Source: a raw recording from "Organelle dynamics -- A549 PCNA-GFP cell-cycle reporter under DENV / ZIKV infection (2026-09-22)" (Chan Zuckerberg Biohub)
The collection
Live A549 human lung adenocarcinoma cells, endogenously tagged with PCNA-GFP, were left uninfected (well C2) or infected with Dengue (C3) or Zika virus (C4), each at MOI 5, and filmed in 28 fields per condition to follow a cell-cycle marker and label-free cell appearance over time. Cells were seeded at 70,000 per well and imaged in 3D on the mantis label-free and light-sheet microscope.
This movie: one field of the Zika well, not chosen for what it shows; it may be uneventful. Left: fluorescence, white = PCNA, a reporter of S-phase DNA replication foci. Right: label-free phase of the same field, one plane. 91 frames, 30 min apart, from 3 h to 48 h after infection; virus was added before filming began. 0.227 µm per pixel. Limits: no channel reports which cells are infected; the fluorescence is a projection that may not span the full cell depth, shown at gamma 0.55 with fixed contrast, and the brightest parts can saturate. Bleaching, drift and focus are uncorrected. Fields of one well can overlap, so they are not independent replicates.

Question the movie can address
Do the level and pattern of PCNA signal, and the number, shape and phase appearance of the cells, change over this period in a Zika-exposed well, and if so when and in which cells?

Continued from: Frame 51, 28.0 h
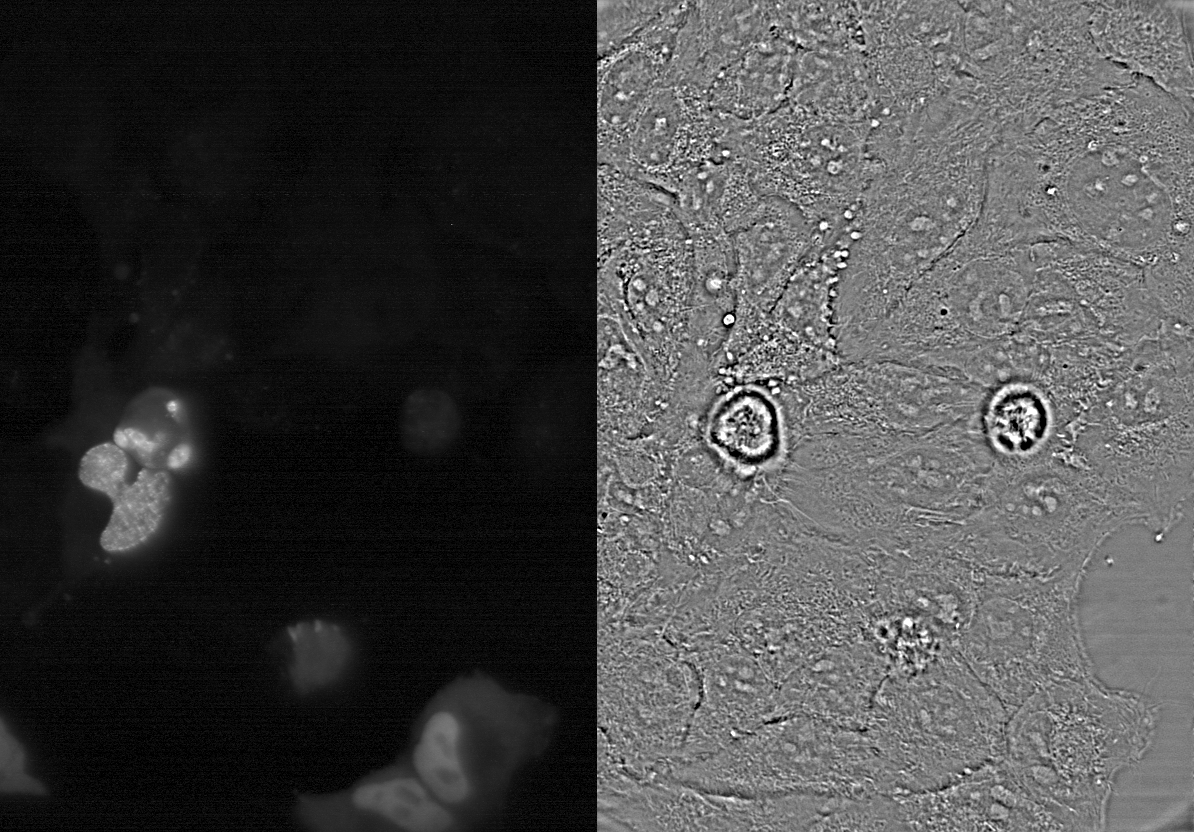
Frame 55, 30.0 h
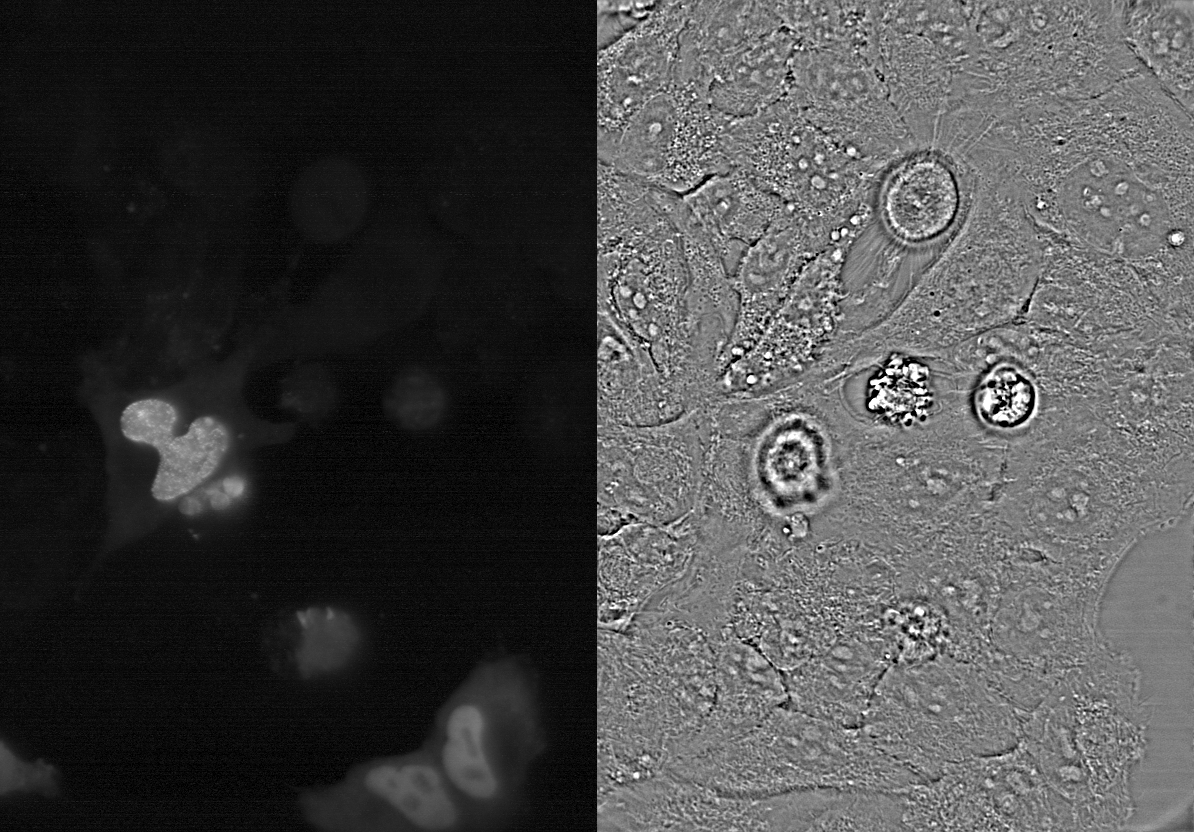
Another PCNA-faint cell inside the patch dies. It was flat with visible nucleoli at 28.0 h, had collapsed into a granular mass by 28.5 h, and was a compact cluster of blebs by 29.0 h, the same abrupt contraction seen in earlier deaths and probably apoptosis. It lay beside an older corpse, but that does not show that death spreads between neighbours.

The dead sister's corpse and its living sister come to overlap. Rounded PCNA fragments remain beside the living nucleus, but the corpse's diffuse PCNA cannot be separated from the living cell beneath it, so leakage cannot be judged. The living sister has spread new processes and still carries foci and a lined rim, about 16.5 h into S phase, outlasting its sister.

Division probably continues: a cell at the patch's inner margin is a rounded dome with retraction fibres at 28.5 h and flat by 29.5 h, and a PCNA-faint cell, flat at 29.5 h, is a smooth sphere with retraction fibres at 30.0 h. The lowest cell's daughters remain diffuse about 12 h after birth. That is much longer than the two sisters' G1, but an uninfected cell of this experiment also stayed diffuse for about 20 h before S phase.

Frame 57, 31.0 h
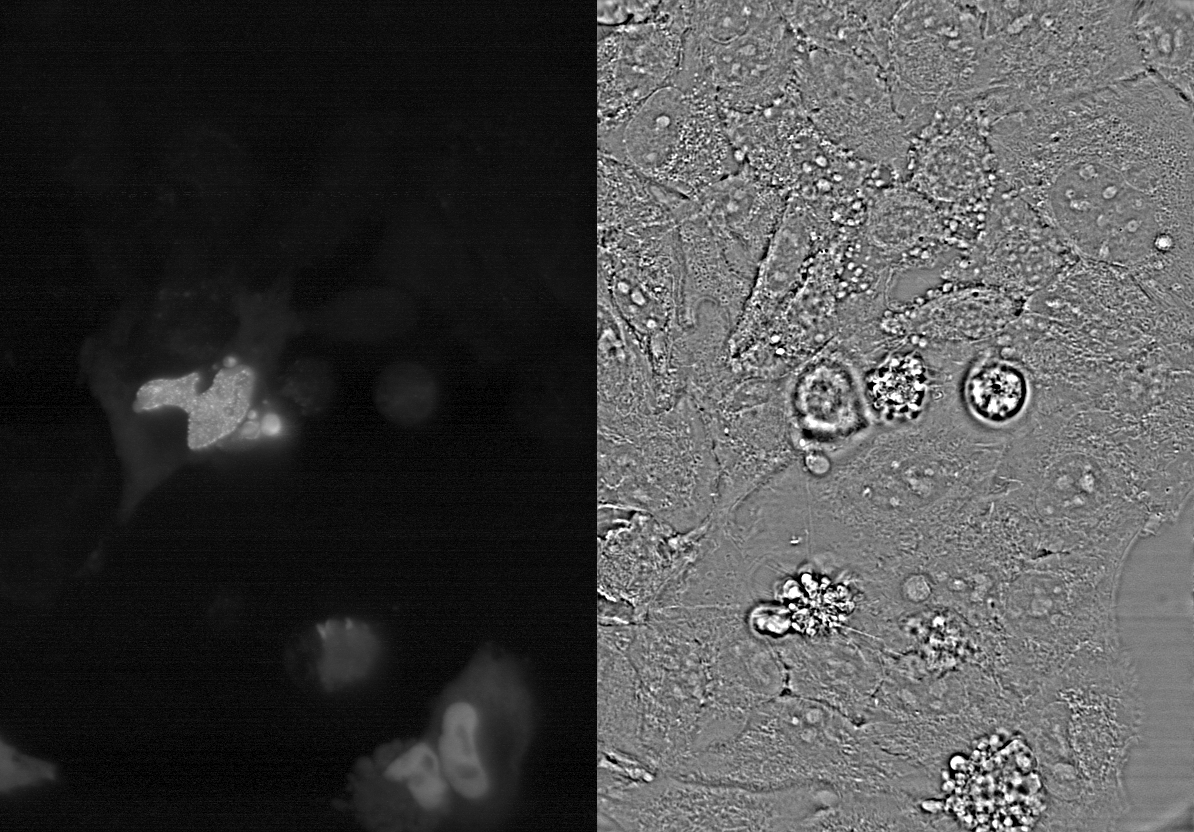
One of the lowest cell's two G1 daughters begins to die. At 30.5 h it was spread with an intact nucleus; by 31.0 h its cytoplasm has contracted into a large mass of refractile blebs. PCNA remains diffuse in a smaller, angular nucleus that has not fragmented, so cortical contraction, probably caspase-driven, is running ahead of nuclear breakup. It never visibly entered S phase, unlike the sister that died while replicating, so death is not confined to one cycle stage. Its own sister stays intact.

A PCNA-faint cell beside the old granular remnant also collapses, retracting with blebs along its processes at 30.5 h and becoming a compact bleb cluster by 31.0 h. Deaths are becoming more frequent, which fits viral damage, but infection is unmarked.

Division continues: the smooth sphere became two blebbing daughters by 30.5 h, which then flattened. A neighbour also rounded and respread within the hour, probably dividing. The surviving replicating sister keeps its foci and rim at about 17.5 h of S phase, its nucleus now more angular.

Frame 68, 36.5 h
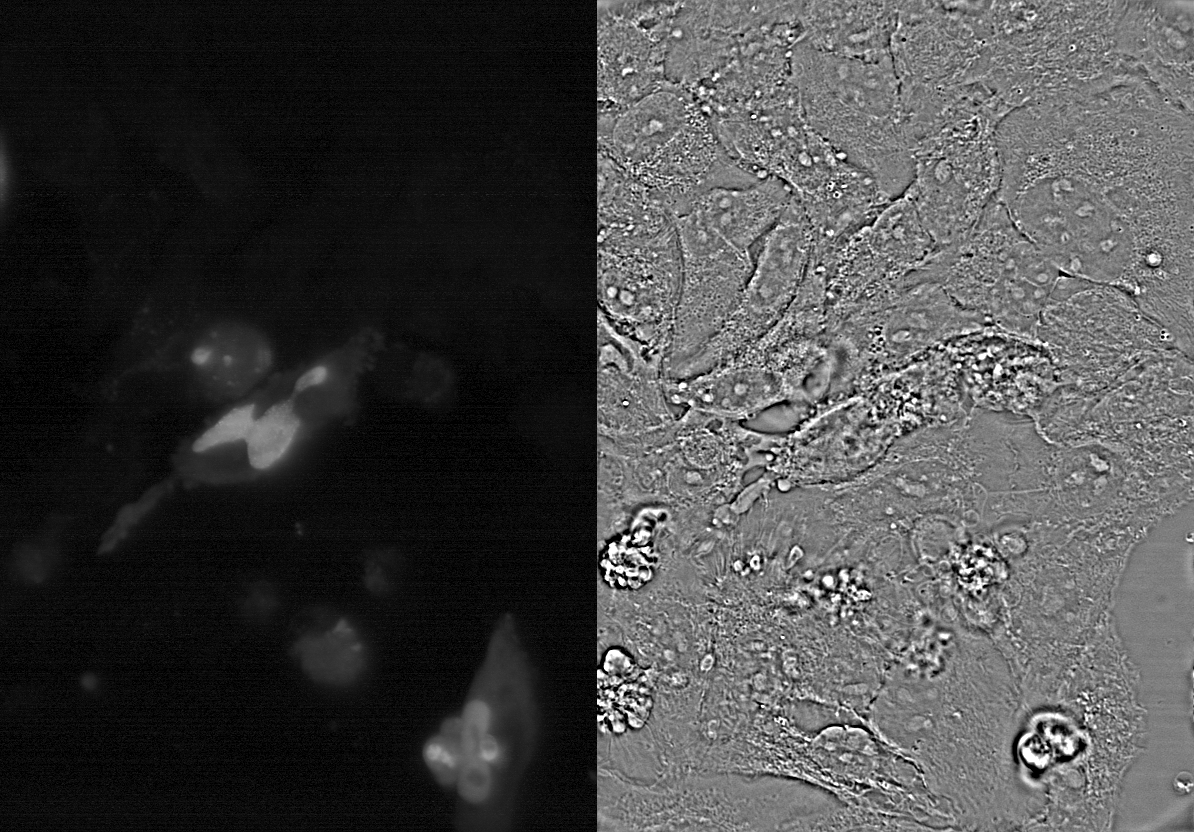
Death is now overtaking division: several more cells contract and bleb, and no division is clearly resolved. Below the patch centre, a PCNA-faint cell pulls in on retraction fibres from 33.0 h and becomes a bleb cluster by 33.5 h. A second, nearer the middle, retracts at 34.0 h and opens a fibre-crossed gap. A contracted cell at the left edge follows by 36.0 h, beside a second cluster, probably by apoptosis. This clustering in time fits viral damage, but infection remains unmarked.

The surviving replicating sister's foci fade from about 32 h and are barely above a diffuse background by 33.0–34.5 h, about 20 h into S phase. By 36.5 h its PCNA is smooth, its nucleus has a bright bud on a thin neck, and its body has narrowed. It may have reached G2, but no coarse late-S pattern was seen, so failing replication before death is equally possible; focus may also blur foci.

The dying G1 daughter's nuclear PCNA had formed separate bright bodies by 35.5 h, so fragmentation followed blebbing by hours. Its sister stays diffuse, about 19 h after birth. A pale ball with PCNA-bright fragments, probably the dead replicating sister, still holds a diffuse haze, so its membrane retains soluble protein about 10 h after it began to die.

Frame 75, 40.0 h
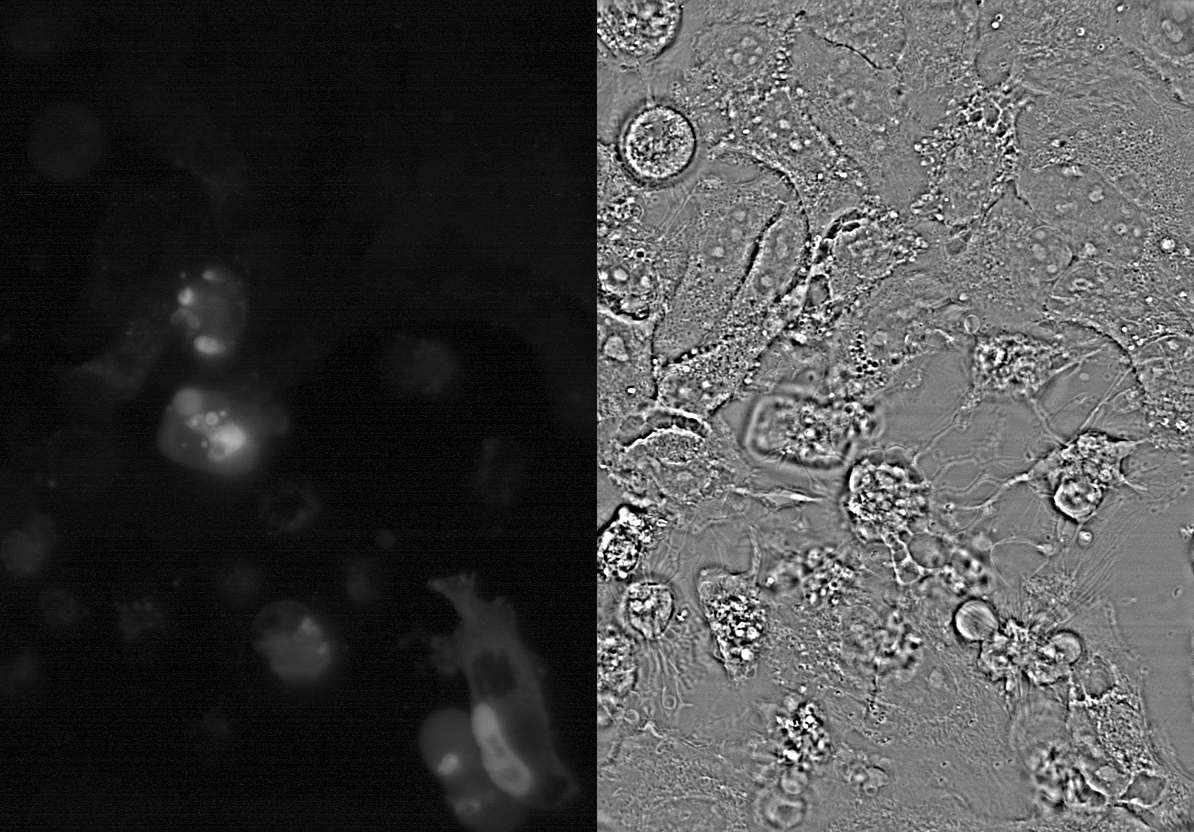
The surviving replicating sister has now died, so its smoothing PCNA at 36.5 h did not lead to mitosis. Its nucleus grew PCNA-bright buds at both ends by 37.0–37.5 h, then broke into many compact bodies as the cell contracted and blebbed at 38.0 h. By 39.0 h it was a smooth, swollen corpse, repeating its sister's probable apoptosis about 24 h after S entry, although whether it had finished replication remains unknown.

Death spreads across the lower patch: PCNA-faint cells collapse at 37.0 h, and more pull in by 39.0 h, leaving retraction fibres over bare gaps. The upper patch still holds spread cells with clear nucleoli. A granular sphere there, rounded by 39.0 h, could be mitotic or dying.

The lowest cell's surviving daughter keeps diffuse nuclear PCNA, but a PCNA-excluding cavity enlarges in its cytoplasm from 38.0 h. A PCNA-faint cell above also becomes foamy. Both probably contain vacuoles; Zika causes such vacuolation in other cells, but infection remains unmarked here.

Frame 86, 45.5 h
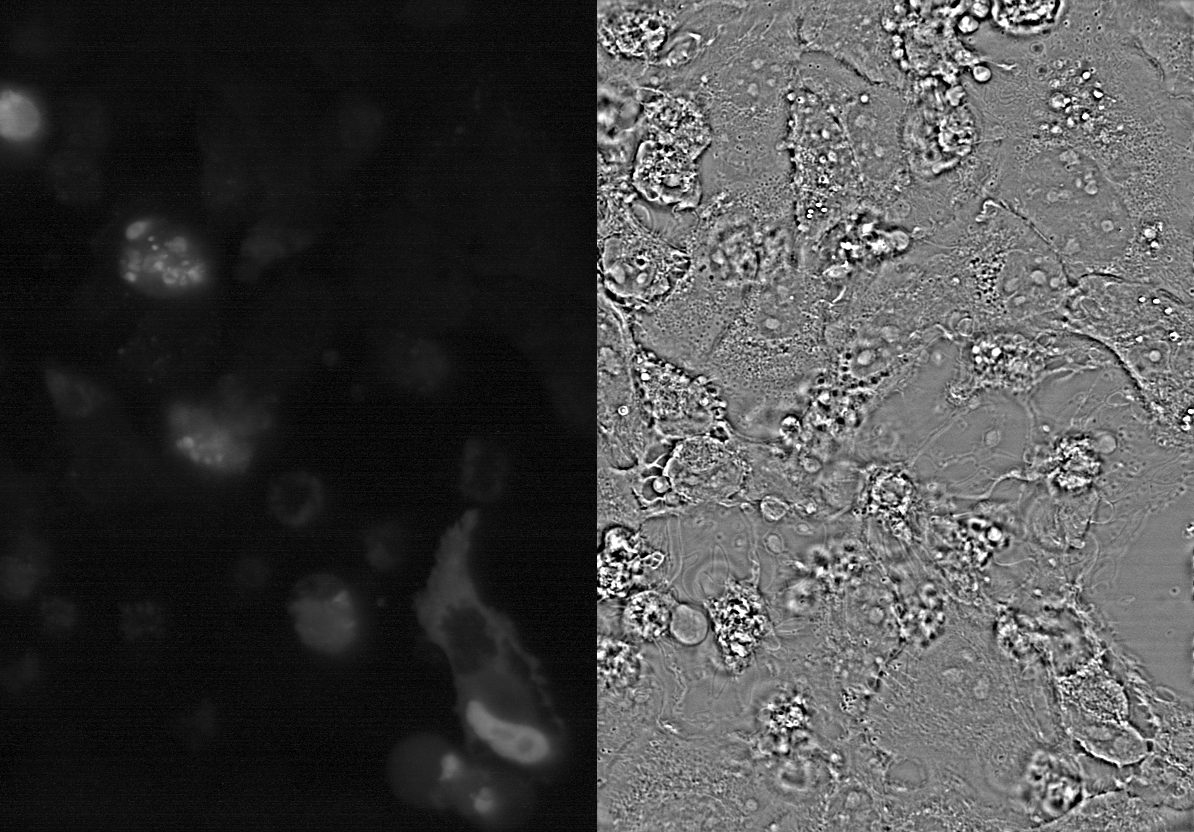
Division and death continue together, with death now reaching the upper patch. The granular sphere was mitotic: it stayed rounded from 39.0 to 40.5 h, became two round daughters by 41.0 h and flattened by 42.0 h. Zika exposure has therefore not imposed a uniform mitotic block 41 h after virus was added, although this cell stayed rounded for about 2 h, longer than the 0.5 to 1 h of earlier divisions. By 44.5 h contracted granular bodies lie where the pair spread, perhaps those daughters dying.

PCNA-faint neighbours also collapse. The foamy upper cell narrows by 42.0 h and is a bleb cluster by 43.5 h, and a second cell with clear vacuoles collapses by 42.5–43.0 h, so vacuolation probably preceded both deaths.

The last replicating sister's corpse loses its outline between 41.0 and 43.0 h and its diffuse PCNA dims, consistent with membrane rupture and leakage (secondary necrosis). The fragment-filled corpse above it fades by 42.0 h; a similar one appearing at 43.5 h may be the same body, loosely attached.

The lowest cell's surviving daughter stays spread without replication foci about 28 h after birth. Its PCNA-excluding cavity has enlarged in the process, away from the nucleus. The crescent-shaped nucleus instead curves around a rounded, granular, PCNA-poor mass beside it, perhaps reorganised ER.

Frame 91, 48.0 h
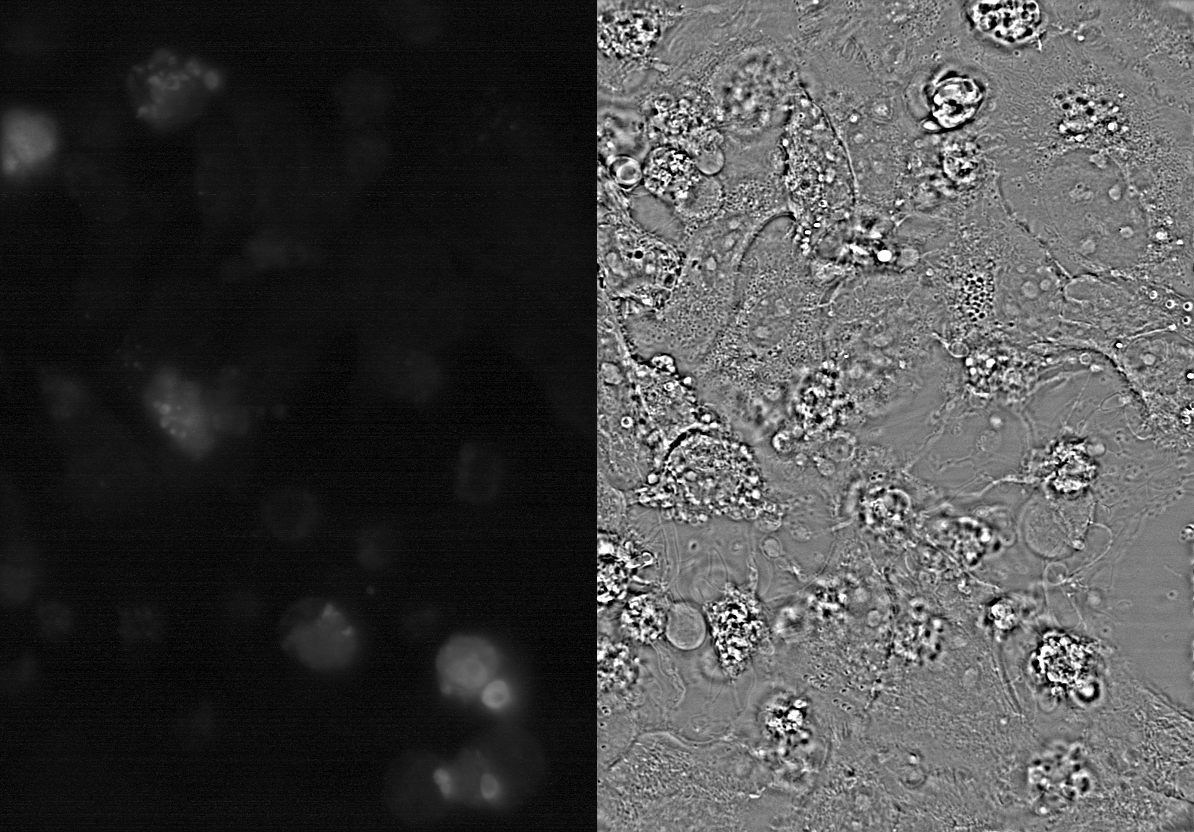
The lowest cell's last surviving daughter dies about 29 h after birth, without ever showing replication foci. It was still spread at 47.0 h, with its cavity and crescent nucleus intact, then by 47.5 h had contracted into large blebs. By 48.0 h it is a round, granular body with PCNA spread through it and one brighter compact fragment, so nuclear containment has probably failed during apoptosis. Vacuolation lasted about 9 h before this collapse and may reflect the stress that led to it. All four daughters followed from the two PCNA-bright divisions have now died, two after entering S phase and two without visibly entering it.

The fragment-filled corpse shifts abruptly by 46.5 h and its PCNA fragments move to its margin, supporting loose attachment. Beside the bare gap, a PCNA-faint cell gathers vesicles or blebs at its edge, while one farther inside shows a sharper vacuole cluster. Spread cells with clear nucleoli persist, so damage is uneven. The late wave of death fits Zika, but without infection labels it cannot be assigned.

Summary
PCNA is diffuse outside S phase and gathers into foci where DNA is copied, so its pattern follows cell-cycle progress in the few brightly tagged cells. Early on the cycle ran to completion. One cell went from mid S at 3.0 h through late S at 5.5 h, lost its last foci by about 6.0–6.5 h, was in mitosis at 7.5 h and had divided by 8.0 h. Another replicated for about 10 h and was two cells by 17.5 h. Their daughters did less well. Two entered S phase at 12.0 and 13.5 h, never showed a coarse late-S pattern, and died at 26.5 and 38.0 h. The other two never visibly replicated and began dying at 31.0 and 47.5 h. Most deaths looked apoptotic: contraction, blebbing and, in several cells, nuclear fragmentation, followed by swelling or leakage. The first deaths came by 17.0 and 19.0 h, while PCNA-faint cells kept dividing, the last clear division by 41.0 h. By 48.0 h collapsed bodies and bare gaps broke up the patch, although some spread cells persisted.

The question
Yes, both change, but the movie answers only partly. PCNA changes first reflect ordinary cycling (3.0–15.0 h), then fading foci, fragmentation and dim, diffuse corpses; at 48.0 h no replicating nucleus is visible. Spread cells contract into blebbing bodies, sparsely from 17.0 h, more often from about 28 h, and widely by 48.0 h. Compare 7.5, 20.5, 30.0 and 48.0 h. Three uninfected fields of the same experiment stay a nearly continuous sheet to the end, with few collapsed cells and some nuclei still replicating, whereas another Zika field also fills with collapsed bodies from about 28 h. The loss therefore goes with the Zika well, as expected from reports of A549 apoptosis 48 h after high-dose infection [PMC7349056]. Without infection labels it cannot be assigned to virus in any one cell, and these fields come from one well per condition. Migration and drift prevent an exact count, and PCNA timing rests on a few related cells.

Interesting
1. The two replicating daughters died without passing through late S. In uninfected cells foci contrast roughly doubled in the last hours of a 13 to 19 h S phase, then vanished; in these sisters it faded instead, before death at 14.5 h in one and to a diffuse level by about 20 h in the other. Their S phases were not clearly slow by that standard. Stalled replication is a guess. EdU pulses, DNA-fibre assays and γH2AX staining, with a viral-antigen stain, would test it.

2. Sisters died at different times: 11.5 h apart in one pair, about 16.5 h in the other. Unequal viral load or inherited survival factors could explain this. The timing is reliable, but two pairs are too few to generalise. Lineage tracking with a live Zika reporter and a caspase sensor would help.

3. The last daughter's nucleus curved around a rounded, PCNA-poor mass, a zone already present by about 22 h and granular in phase later, while a separate PCNA-excluding cavity grew in its process for about 9 h before collapse. A PCNA-faint cell shows a similar granular mass with vacuoles. Zika gathers ER and cytoskeleton near the nucleus in other cells [PMC10766649] and can dilate ER into vacuoles [PMC6971992], so both are plausible viral effects, but a crowded organelle zone is not excluded. ER and endolysosomal markers, dsRNA staining, and inhibitors of vacuolation or caspases could separate cause from consequence.

